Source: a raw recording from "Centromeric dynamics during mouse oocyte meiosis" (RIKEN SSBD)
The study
Confocal time-lapses of mouse oocytes in meiosis, on SUMO, PIAS ligases, Sgo2 and PP2A at centromeres, and on centromeric cohesion.

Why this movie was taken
It is one of several recordings of a two-tag fusion directed to kinetochores, mEGFP-Rec8f-mCherry-CENP-C. By its name, Rec8f is a cleavable Rec8 fragment lying between the two tags, so the colours can be compared; a companion set uses a non-cleavable version, Rec8f(nc). The file name suggests Figure S4A. Left panel: fluorescence, maximum projection of 5 planes 3.9 µm apart; green is mEGFP and magenta mCherry, probably both on the fusion (the archive's colour key seems copied from another set). Right panel: transmitted light, middle plane only. 165 frames, about 2.03 min apart, 0 to 332.7 min; 0.138 µm per pixel, 35 µm field. The meiotic stage at the first frame is not recorded, and no treatment is stated. Whole-field jumps are probably microscope re-centring. Images are smoothed, gamma 0.8, with fixed contrast per channel; bleaching is uncorrected, and the coarse planes limit depth detail.
Question the movie was meant to answer (inferred from the construct): do the mEGFP and mCherry signals at kinetochores change relative to each other during meiosis, and if so when and where?

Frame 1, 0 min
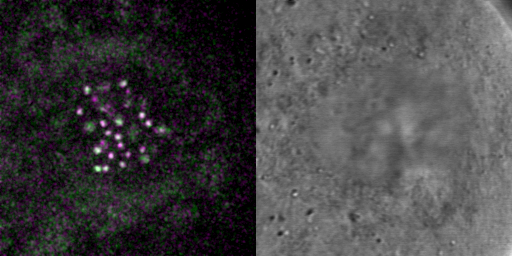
This mouse oocyte is in meiosis, probably prometaphase or metaphase I, with its kinetochores still in one group. In meiosis I, mouse oocytes normally carry 20 bivalents, each a pair of homologous chromosomes held together by Rec8 cohesin beyond their crossovers. Paired sister kinetochores act as one unit, giving about 40 attachment sites. At anaphase I, APC/C-driven loss of securin and cyclin B1 frees separase, which cleaves Rec8 on chromosome arms. Sgo2–PP2A keeps centromeric Rec8 dephosphorylated and resistant, so sisters stay joined until meiosis II.

The fusion brings that chemistry to the kinetochore. CENP-C should anchor mCherry there, while mEGFP stays attached only through the Rec8 fragment. Cleavage should therefore release mEGFP and leave mCherry; loss of the whole fusion or bleaching could lower both.

For now the fusion looks largely intact: most kinetochores carry both tags, though the balance varies between them, perhaps from depth or noise, so this is a baseline rather than evidence of cutting. The kinetochores spread over roughly 12 µm, with neither a tight plate nor two separated sets. Transmitted light shows a smooth, granule-poor region around them, probably the spindle excluding organelles, and no clear nuclear envelope or nucleolus, which fits a stage after germinal vesicle breakdown.

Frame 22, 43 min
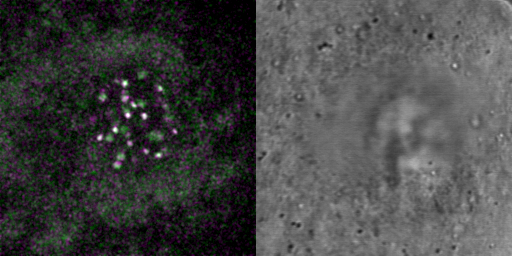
The oocyte is still held before anaphase I, and its kinetochores keep moving without separating. They rearrange from one time point to the next but remain a single group about 10–12 µm across, neither tightening into a plate nor parting into two sets. This fits bivalents attaching to and jostling on the spindle while arm cohesin still joins the homologs. The spindle checkpoint is probably restraining APC/C, which would keep separase inhibited, though neither is reported here.

The fusion gives no sign of cutting. The sharply focused kinetochores carry both mEGFP and mCherry throughout, and if anything fewer look mCherry-dominated than at the start, the opposite of what cleavage would do. The dim, broad spots that lean toward mEGFP are probably kinetochores lying between the coarse planes, since they come and go among neighbouring time points. The granule-poor zone around the group also persists, so the spindle region is probably still intact.

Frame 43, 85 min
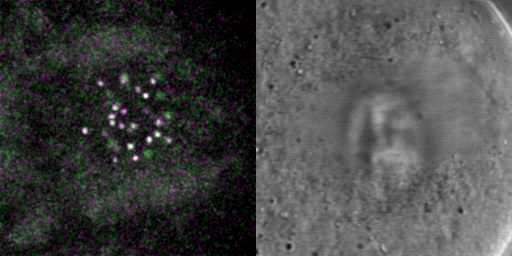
The oocyte is still before anaphase I, with homologs evidently held together while the kinetochores keep shifting. They remain one loose group roughly 10–12 µm across. The group briefly narrows near 71 min but widens again, so this is not yet stable alignment. A kinetochore carrying both tags now lies apart on the side away from the cortex, perhaps on a bivalent still being pulled into line.

The fusion remains largely intact. Individual kinetochores lean toward either tag, but the balance of the brightest ones barely changes between 65 and 77 min and is only about 10% lower in mEGFP at 85 min, a dip no larger than at 0 min. Cleavage should lower mEGFP at most kinetochores and keep it low, so focus and noise explain these differences better, and separase is probably still inhibited.

A faint cytoplasmic haze flanks the darker, granule-poor zone around the kinetochores. It is probably organelle autofluorescence or unbound fusion excluded by the spindle. More cortex has entered view, but its distance from the kinetochores, about 20 µm, changes too little to show spindle migration.

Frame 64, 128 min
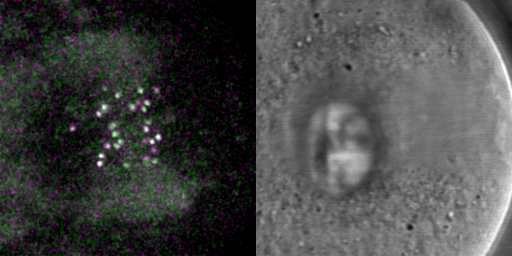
The bivalents appear to be coming under bipolar tension, with anaphase not yet begun. From about 105 min the kinetochores, still loosely grouped at 93 min, fall into two rows about 5 µm apart, each roughly 10 µm long. The gap does not grow by 128 min, so homologs are probably stretched toward opposite poles but held by arm cohesin. A tight plate of kinetochores is not expected here: bioriented bivalents place their kinetochores on either side of the plate.

The spindle axis probably points toward the cortex, since the rows lie across that direction and the granule-poor zone extends toward it. The kinetochores are now nearer 18 than 20 µm from the cortex. The curvature of the visible cortex has not changed, so this looks more like early spindle migration than a new optical section.

A kinetochore again lies apart on the inner side from 114 min, probably on a bivalent not yet aligned. It favours mEGFP at 116 min, is bright in both tags at 118 min and favours mCherry from 120 to 126 min, but carries clear mEGFP again at 128 min. Cut fusion could not recover so fast; a depth difference between planes is likelier.

Both tags persist in both rows without a general shift toward mCherry, so the fusion is uncut as far as visible. The flanking haze also carries both signals, so it does not indicate released mEGFP.

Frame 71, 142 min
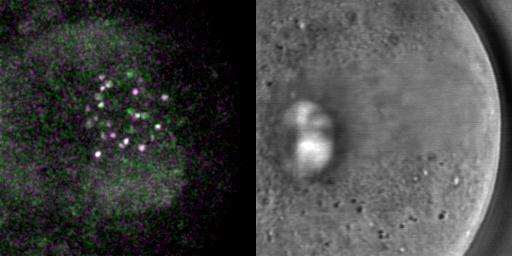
The bivalents remain bioriented but joined: homologs are pulled toward opposite poles without separating. The two kinetochore rows are clearest at 136–140 min, and their spacing stays near 5–6 µm rather than growing. From 132 to 140 min, faint parallel streaks lie between the rows along the presumed spindle axis. They are probably stretched bivalents or microtubule bundles, which supports that orientation. The rows look less ordered at 142 min, but the focal plane also changed.

Alignment is incomplete. A kinetochore still lies apart on the inner side in most time points, and another appears on the cortical side from 130 min. They could mark bivalents lagging near each pole. In other mouse oocytes, one or a few such bivalents generally do not block anaphase I, because several tensionless kinetochores seem to be needed to hold APC/C (PMC3898714), so they need not explain the wait.

The kinetochores are now about 16 µm from the cortex, whose visible curvature is still unchanged, and their distance from a large refractile inclusion grew from about 6 to 10 µm. Slow spindle migration is likely, though the inclusion itself may be moving.

The inner kinetochore favours mCherry at 130–132 min but carries balanced tags at 138 min, and both tags persist in both rows, so Rec8f cleavage is still not evident.

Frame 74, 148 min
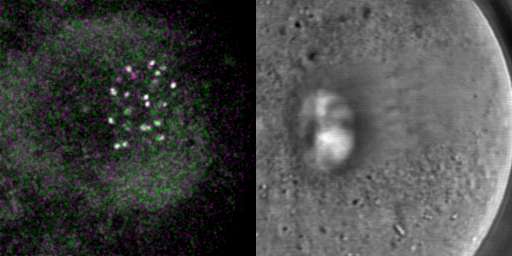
The bivalents stay bioriented and under tension, and anaphase I has not started. The kinetochore rows blur at 144 min but are readable again at 146 and 148 min, still roughly 5 µm apart, so homologs are being pulled toward opposite poles without parting. At 148 min, short faint streaks reappear in transmitted light between the rows, parallel to the presumed spindle axis. Their position favours stretched bivalents over microtubule bundles alone.

A kinetochore lies well apart on the inner side only at 146 min, when the focal plane also shifts. The unaligned bivalent may therefore persist outside the sampled planes, so its absence at 148 min does not show completed alignment.

The kinetochores remain about 15–16 µm from the cortex and 10 µm from the refractile inclusion, so spindle migration is not measurable here.

Most sharply focused kinetochores in both rows still carry mEGFP with mCherry, giving no evidence of Rec8f cleavage; separase is probably still inhibited.

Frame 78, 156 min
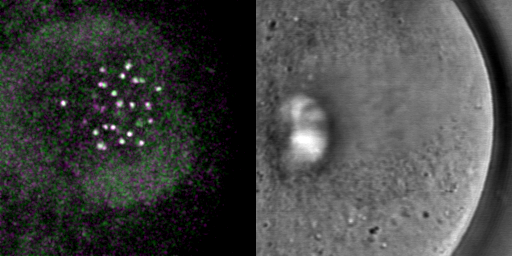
The bivalents remain joined, so the oocyte is still before anaphase I. Their kinetochores form two readable rows at 150 min, with faint streaks between them along the presumed spindle axis. By 152–156 min more kinetochores lie between the rows and the pattern weakens, but the spacing stays near 5 µm. This fits bivalents shifting along the axis, each held under tension by arm cohesin, rather than homologs separating.

One kinetochore lies about 5 µm inward of the inner row at 152, 154 and 156 min, supporting the suggestion that an unaligned bivalent persisted outside the sampled planes. Its gap resembles the row spacing, so its homologous partner may sit in or near the inner row, making this a bivalent displaced toward the inner pole.

The overall tag balance hardly changes between 150 and 156 min. The outlier is mCherry-dominated at 154 min yet carries equal, bright tags two minutes later. Rec8f cleavage would not reverse this way, so the fusion is probably still intact. The group remains about 15–16 µm from the cortex, showing no further migration.

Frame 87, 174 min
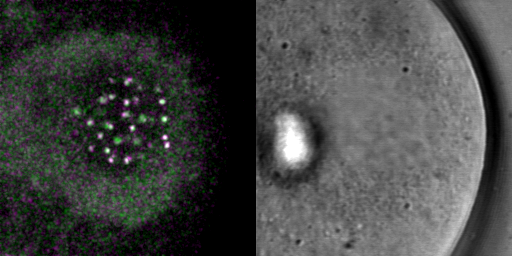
The bivalents are still joined and jostling along the spindle, so anaphase I has not begun. The two-row pattern has loosened. From 166 min, three or four kinetochores lie on the cortical side of the main group, and at 174 min four form a clear outer set about 5 µm from a middle file. That gap matches earlier homolog spacing, so these could be bivalents displaced toward the cortical pole, with partners in the middle file. Homologs separating would instead clear the middle, which remains full of kinetochores.

A spindle beginning to tilt out of the imaging plane would also break up the rows. The cytoplasmic haze, which earlier flanked the spindle mainly on two sides, now closes around its inner side as well, as a shell of organelles would look when the spindle is viewed more end-on. In other mouse oocytes, mitochondria surround the meiosis I spindle in this way (PMC6959240).

The isolated inner kinetochore persists at 158, 160 and 164 min. Later inner kinetochores lie nearer the group, possibly through congression, though identity is uncertain across the coarse planes.

Both tags persist among sharply focused kinetochores without a lasting shift toward mCherry, so Rec8f cleavage is still not evident.

The kinetochores come about 2 µm nearer the cortex, to roughly 14 µm, while the inclusion recedes to about 13 µm. The visible cortex also curves more tightly, so a shifting optical section contributes and the migrated distance is uncertain.

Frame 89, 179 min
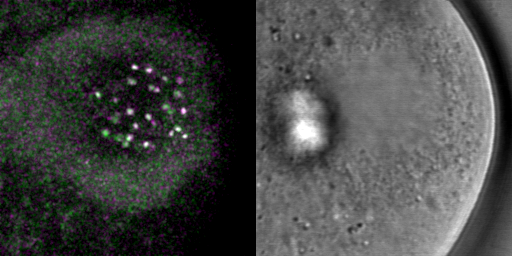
The bivalents are still jostling on the spindle with their homologs joined, so anaphase I has not begun. The cortical set of four breaks up at 176 min, when several kinetochores instead form a short file pointing toward the cortex. At 179 min about six lie along the cortical side, but others still fill the middle and the whole group remains about 12 µm deep. Parting homologs would clear the middle and lengthen the group.

The outermost kinetochores sit near the edge of the granule-poor zone, with granular cytoplasm still between it and the cortex. That leaves little visible room for a cortical half-spindle, so a tilted spindle now seems at least as likely as my bivalents displaced toward the pole. The group appears 1–1.5 µm nearer the cortex, but the focal plane changed, so migration is unproven.

Many kinetochores lean toward mEGFP at 176 min and look balanced at 179 min, opposite to what Rec8f cleavage would cause.

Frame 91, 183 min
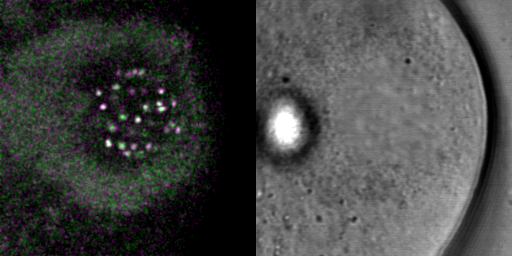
The oocyte remains before anaphase I, and its spindle now seems to be turning its axis out of the imaging plane. At 181–183 min many kinetochores form close pairs about 2 µm apart, lying along the earlier spindle axis, where homologous kinetochores had stood about 5 µm apart. Foreshortening of joined, bioriented bivalents would do this. Chance neighbours could add some pairs, but would not favour one direction.

By 183 min many kinetochores lie around a rounded outline about 11 µm across, with several still inside it. A bivalent plate or belt viewed partly along the spindle axis would look like this, which strengthens the tilted-spindle reading over bivalents displaced toward the cortical pole. Parting homologs should instead leave two sets with a cleared middle.

The kinetochore group stays about 12–13 µm from the cortex, while the refractile inclusion sits 1.5–2 µm farther inward. The inclusion may have moved or changed focus, so its recession is poor evidence for spindle migration.

Most bright kinetochores retain both tags, and the few leaning toward either tag differ between time points. Rec8f cleavage is still not evident.

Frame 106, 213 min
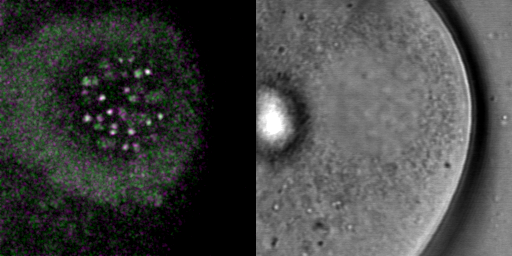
The oocyte is still before anaphase I, and its bivalents are now seen nearly end-on. From 185 min many kinetochores lie in close pairs about 1.5 µm apart, all along the former spindle axis and clearest at 193–197 min. They are probably the two homologous kinetochores of one bivalent, one above the other. If the bivalents are still stretched by about 5 µm, their axis lies within about 20° of the line of sight.

Other features agree. The granule-poor zone is roughly round, about 13–14 µm across, with dot-like mottling at 193–199 min in place of the earlier parallel streaks, as expected for bivalents viewed along their length. Haze surrounds most of the zone instead of lying mainly on two sides.

The group keeps an extent of about 10–12 µm and never clears its middle. The close pairs show homologs still held together in register, so arm cohesin is probably intact.

The kinetochores stay about 12–13 µm from the cortex, giving no evidence of further sideways migration. Several are dimmer at 213 min, but the sharply focused ones keep both tags. Defocus therefore explains this better than Rec8f cleavage.

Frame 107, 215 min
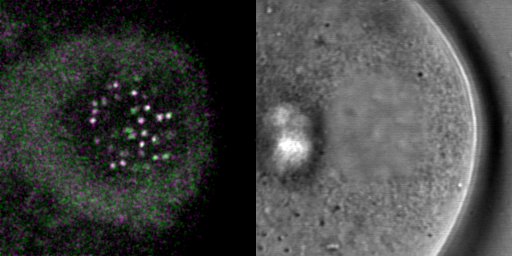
The oocyte is still before anaphase I, with its homologs apparently joined and its spindle still viewed steeply. The kinetochores stay in one group, about 10 by 12 µm, with no lengthening. Several still sit in close pairs roughly 1.5 µm apart, on the cortical side and along the group's edge, pointing along the former spindle axis or slightly off it. These probably remain foreshortened bivalents.

One kinetochore file runs near the middle, separated from an inner arc by a sparse gap of up to about 6 µm. This resembles the earlier homolog spacing, but a bivalent turned back to a side view should lose its close pairing, so the gap more probably reflects which depths are sampled. Separating homologs should instead leave two clean sets.

Many kinetochores look bright and sharp again, so defocus explains the 213 min dimming better than bleaching, which would not reverse. Most carry both tags, and a few lean toward mEGFP, so Rec8f cleavage is still not evident and separase is probably still inhibited. The group remains about 12–13 µm from the cortex, with no measurable migration.

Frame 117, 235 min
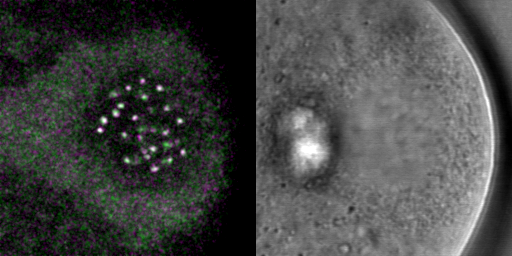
The oocyte is still before anaphase I, and its spindle keeps its steep tilt while the bivalents begin to swing. Close kinetochore pairs persist, now about 2 µm apart, and by 227–235 min they point roughly 20–25° away from their earlier direction. Such pairs mean homologs still face each other across joined bivalents. Because the axis is seen almost end-on, a small change in tilt could produce this apparent turn.

The group is about 11–12 µm across at 235 min and never parts into two clean sets. The sparse gap seen at 215 min fills by 219 min, so it was not the start of separation.

The refractile inclusion goes from two-lobed at 215 min to a rounded, dark-rimmed body by 217–225 min and back by 235 min, most likely because the focal plane cycles. The granule-poor zone is roundish throughout, with mottling clearest at 219–229 min, as expected of bivalents viewed along a tilted spindle.

Individual kinetochores lean toward either tag, but the overall balance is the same at 225 and 235 min. Rec8f cleavage is therefore still not evident. The group remains about 12–13 µm from the cortex, giving no sign of spindle migration.

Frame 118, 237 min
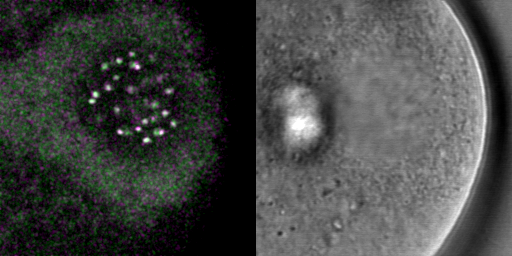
The oocyte remains before anaphase I, and its kinetochores barely rearrange over these two minutes. Once the whole-field shift is discounted, most bright kinetochores can be paired between 235 and 237 min, with relative displacements of about 0.3 µm, about twice as many as chance would give. The group keeps its extent of about 11–12 µm, so homologs are not parting.

Many kinetochores thus keep their neighbours for at least one interval. Such coherence fits attachment to a shared spindle, but a single quiet interval does not prove that attachments are stable. Several kinetochores near the middle and on the cortical side dim, probably because small depth changes between the coarse planes matter more than sideways travel, especially with bivalents standing nearly along the line of sight.

The bright, matched kinetochores still carry both tags, so Rec8f cleavage is not evident and separase is probably still inhibited. The group stays about 13 µm from the cortex, giving no sign of spindle migration.

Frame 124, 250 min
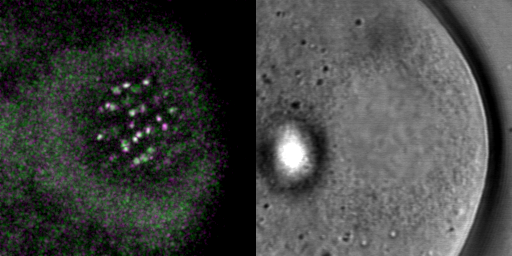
The oocyte is still before anaphase I after about 250 min, with its homologs probably joined and its bivalents shifting only modestly. The kinetochores stay in one group about 11 µm across, neither lengthening nor clearing its middle.

From 239 to 250 min many kinetochores fall into short, roughly parallel files of two or more, their neighbours about 2 µm apart and all slanting some 25° away from the direction of the cortex. The same spacing and slant recur through the interval, so chance overlap of the projected planes is unlikely. These are probably joined bivalents seen obliquely on a steeply tilted spindle, which also keeps the granule-poor zone round.

Between 247 and 250 min, one edge of the group keeps a recognisable file of four kinetochores, possibly already present at 245 min, once whole-field shifts are discounted. Neighbours therefore stay together beyond the quiet interval at 237 min, which supports attachment to a shared spindle.

Individual kinetochores lean toward mCherry or mEGFP, but the overall balance shows no lasting, group-wide loss of mEGFP, so Rec8f cleavage is still not evident. The group remains about 12–13 µm from the cortex while the refractile inclusion sits slightly farther inward, so spindle migration is not shown.

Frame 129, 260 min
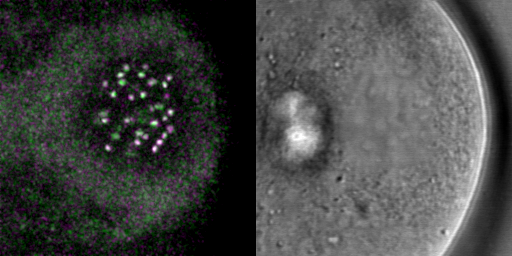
The oocyte is still before anaphase I after 260 min, with its homologs probably still joined inside a roundish spindle region. The kinetochores form one group about 10 by 11–12 µm, with no lengthening and no cleared middle. About 30 are distinguishable at 260 min. With roughly 40 attachment sites expected and some lying between planes, this fits sister kinetochores still acting as single units.

The short files persist, with neighbours still about 2 µm apart, but their slant has increased to roughly 45° from the direction of the cortex. The bivalents therefore seem to keep turning together, as chromosomes on one steeply tilted spindle would. One file along the cortical edge is dim and leans toward mEGFP at 258 min, then sharpens into about four spots leaning toward mCherry at 260 min. If these are the same kinetochores, the focal shift that also makes the inclusion two-lobed again could explain the switch. Local Rec8f cleavage cannot be excluded from one time point, but most other bright kinetochores keep both tags.

The group remains about 12–13 µm from the cortex, so further spindle migration is not shown.

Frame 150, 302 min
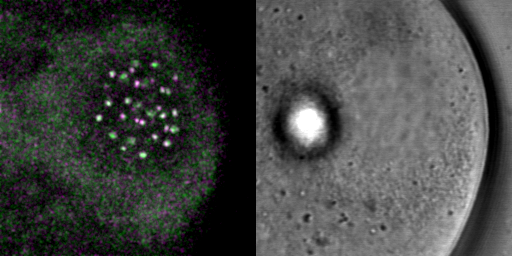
The oocyte remains before anaphase I at 302 min, its homologs probably still joined. The kinetochores stay in one group, about 10 by 12–13 µm at 302 min, without parting into two sets, and the nearby cortex shows no polar-body bulge. In other mouse oocytes, anaphase I comes about 8 hours after nuclear envelope breakdown (PMC12436617). With the starting stage unknown, this wait does not by itself indicate arrest.

Close kinetochore pairs continue, about 2 µm apart at first and nearer 2.5 µm by 284–302 min. Their common direction turns from roughly 45° to 60° away from the cortex direction. The bivalents therefore still stand steeply on a tilted spindle, perhaps slightly less end-on than before. The group remains about 12–13 µm from the cortex, so net sideways migration is not evident.

A kinetochore lies apart on the inner side in several time points from about 276 min, sometimes bright in both tags and sometimes lost between planes, perhaps on a displaced bivalent.

Kinetochores dim at 280 and 296 min but many sharpen by 302 min, while the inclusion alternates between two-lobed and rounded, so focus explains the dimming better than fusion loss. The mCherry-leaning cortical file of 260 min does not persist, weakening the case for local Rec8f cleavage. At 302 min there is no group-wide shift toward mCherry.

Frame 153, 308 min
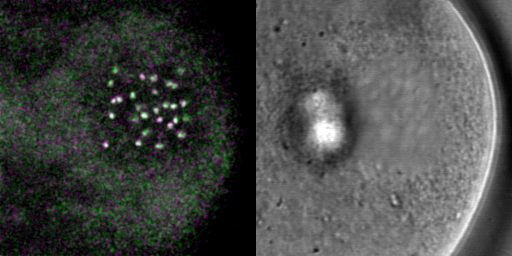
The oocyte remains before anaphase I, and its bivalents, with homologs probably still joined, move largely as a unit on the spindle. Once the whole-field shift is discounted, most sharp kinetochores can be paired between 306 and 308 min, with relative displacements of about 0.3 µm. This recalls the quiet interval near 237 min and supports shared spindle attachment. The group measures about 11 by 10 µm at 308 min, with an occupied middle and no polar-body bulge nearby.

The kinetochore seen apart on the inner side since about 276 min lies about 4 µm from its neighbours at 306 and 308 min. It keeps its place relative to the group, so a displaced bivalent is likelier than a passing edge kinetochore, although its neighbours may lie between planes.

The distance to the cortex stays near 12–13 µm, while the inclusion becomes two-lobed with focus, so migration is not shown. Most bright kinetochores, including the isolated one, carry both tags. Rec8f cleavage is still not evident, and separase is probably still inhibited.

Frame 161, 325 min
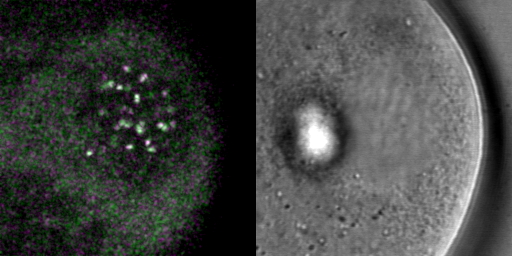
The oocyte is still before anaphase I at 325 min, with its homologs probably joined. The kinetochores part into two loose clusters at 310 min, with a sparse gap of about 3 µm, and a similar but less empty gap appears at 325 min. This is not separation: kinetochores fill the middle at 314, 316 and 323 min. The sparse views coincide with a rounded inclusion and the fuller ones with a two-lobed inclusion, so they probably sample different depths of one largely stable spindle.

The isolated inner kinetochore reappears at 325 min near its 308 min position, once the field shift is discounted, which favours a persistent outlier sampled intermittently.

Close kinetochore pairs, about 2.5 µm apart, now share a direction some 65–70° from that of the cortex. Faint streaks in the granule-poor zone slant the same way at 325 min. Both are probably bivalents seen obliquely, so the projected spindle axis lies closer to parallel with the cortex than at right angles to it, while the spacing, about half the earlier homolog gap, implies it still points steeply out of the plane.

Several kinetochores lean toward mCherry at 310 and 323 min, yet most bright ones retain clear mEGFP at 325 min. Rec8f cleavage is still not evident. The group remains about 12–13 µm from the cortex.

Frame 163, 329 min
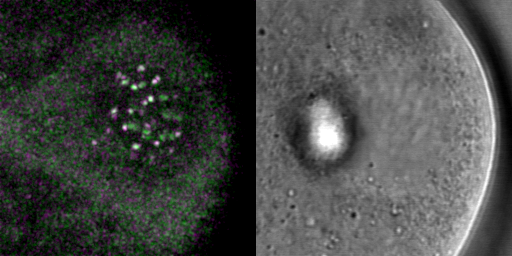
The oocyte is still before anaphase I at 329 min, its homologs probably joined and its bivalents moving only slightly. Once the field shift is discounted, several kinetochores along one edge of the group match from 325 to 329 min within about 0.5 µm. Elsewhere matches are looser. The sparse middle of 325 min is occupied again by 327 min, which supports depth sampling rather than parting.

The isolated inner kinetochore holds its place to 327 min. At 329 min a dim spot lies roughly 1–2 µm away, either the same kinetochore moving or another one sampled. Short slanting streaks, about 2–3 µm long, remain in the granule-poor zone. They run in the direction shared by the close kinetochore pairs and are about as long as those pairs are wide, favouring bivalents on a steeply tilted spindle over microtubules alone.

Dim, broad kinetochores lean toward mEGFP at 329 min, opposite to cleavage, while a few sharp ones lean toward mCherry. Most bright ones carry both tags, so Rec8f cutting is still not evident. The group stays about 12–13 µm from the cortex.

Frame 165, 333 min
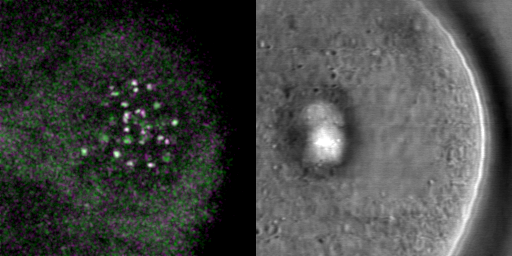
The recording ends with the oocyte still before anaphase I, its homologs probably joined. At 333 min the main kinetochore group remains about 9–10 by 11–12 µm with an occupied middle, 12–13 µm from the cortex, and there is no visible polar-body bulge. Slight cortical ripples accompany stretched granules, so motion during scanning is a likelier cause than contraction, and it also blurs the slanting streaks attributed to bivalents.

The isolated inner kinetochore is barely detectable at 331 min but reappears at 333 min, 3–4 µm from its nearest neighbour and now carrying strong mEGFP. If it is the same kinetochore, the fusion there is uncut, and its bivalent is probably still displaced.

Most bright kinetochores retain both tags after 5.5 hours. Across the movie their mEGFP has, if anything, risen slightly relative to mCherry, the opposite of cutting. In another oocyte from the same set that did enter anaphase I, mEGFP fell by about 40% relative to mCherry within roughly 20 minutes, while its kinetochores drew together. Neither happens here, so separase has probably stayed inhibited. This movie gives a pre-anaphase baseline; it cannot show whether, or where, Rec8f is cut in this oocyte once separase becomes active.

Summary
The mouse oocyte stayed before anaphase I for all 333 minutes. In meiosis I, microtubules pull homologous kinetochores toward opposite poles while arm cohesin resists, until separase cleaves Rec8. Kinetochores formed one loose group, 10–12 µm across, until about 99 min. From about 105 to 150 min they fell into two rows about 5 µm apart, clearest at 136–140 min, with faint streaks between them, which fits bivalents under bipolar tension. The rows loosened by 174 min, and from about 181 min many kinetochores instead formed close pairs, 1.5–2 µm apart along the former spindle axis. The granule-poor region became round and dot-mottled, and haze closed around most of it. The spindle therefore probably tilted until the joined bivalents were seen nearly end-on. From about 227 min the pairs swung together, to 25° by 240–250 min and 65–70° by 305–333 min, widening to about 2.5 µm. No lasting separation or polar-body bulge appeared. Homologs therefore probably remained joined; inhibited separase is inferred, not measured.

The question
This movie answers the question only partly. Kinetochores showed no lasting, group-wide loss of mEGFP relative to mCherry. The ratio at the 20 brightest stayed near its starting value to about 150 min, then rose by 5–8%, opposite to cleavage. Leaning toward mEGFP at 176 min, toward mCherry in the cortical file at 260 min, and toward mCherry at an inner kinetochore at 120–132 min, did not last. In another oocyte with the same construct, the ratio fell by about 40% within roughly 20 minutes around anaphase I, so a comparable change would have been seen here. Focus, noise and uncorrected bleaching still hide small or local changes. The fusion appears largely uncut before anaphase. Because anaphase I was never recorded here, the movie cannot show when or where Rec8f is cleaved in this oocyte, or whether Sgo2–PP2A protects it.

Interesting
1. A kinetochore repeatedly lay apart on the inner side, at 114–164 min and again at about 276–333 min with gaps. It may mark an unaligned bivalent. A single one is unlikely to explain the wait, since rare misaligned bivalents generally do not stop anaphase I in mouse oocytes (PMC3898714). Confidence that it is a bivalent is low to moderate, since identity was lost between planes. Finely spaced z-stacks with Mad2 imaging, then Mps1 inhibition, would test this.

2. The spindle turned and probably migrated. The group's distance from the cortex fell from about 20 to 16 µm by 142 min with the cortex outline unchanged, then to 12–13 µm by 181 min while the outline's radius shrank from about 28 to 23 µm. The first part is probably real migration; the second includes a changing optical section. One possibility is that the spindle then pointed at cortex above or below the plane; rolling of the whole oocyte would look similar. Confidence in the tilt is moderate to high, in its cause low. Whole-oocyte 3D imaging of spindle, actin and membrane would tell.

3. A large refractile inclusion moved relative to the kinetochores, from about 2–6 µm in the first 128 min to 15 µm by 183 min and back to about 10 µm at the end. Companion recordings also contain a refractile body, so an injection droplet is plausible. Its largest recession coincided with the spindle tilt, so both might belong to one rotation or flow. Its movement is moderately certain, its identity a guess. Uninjected controls, lipid dye and particle tracking would test this.

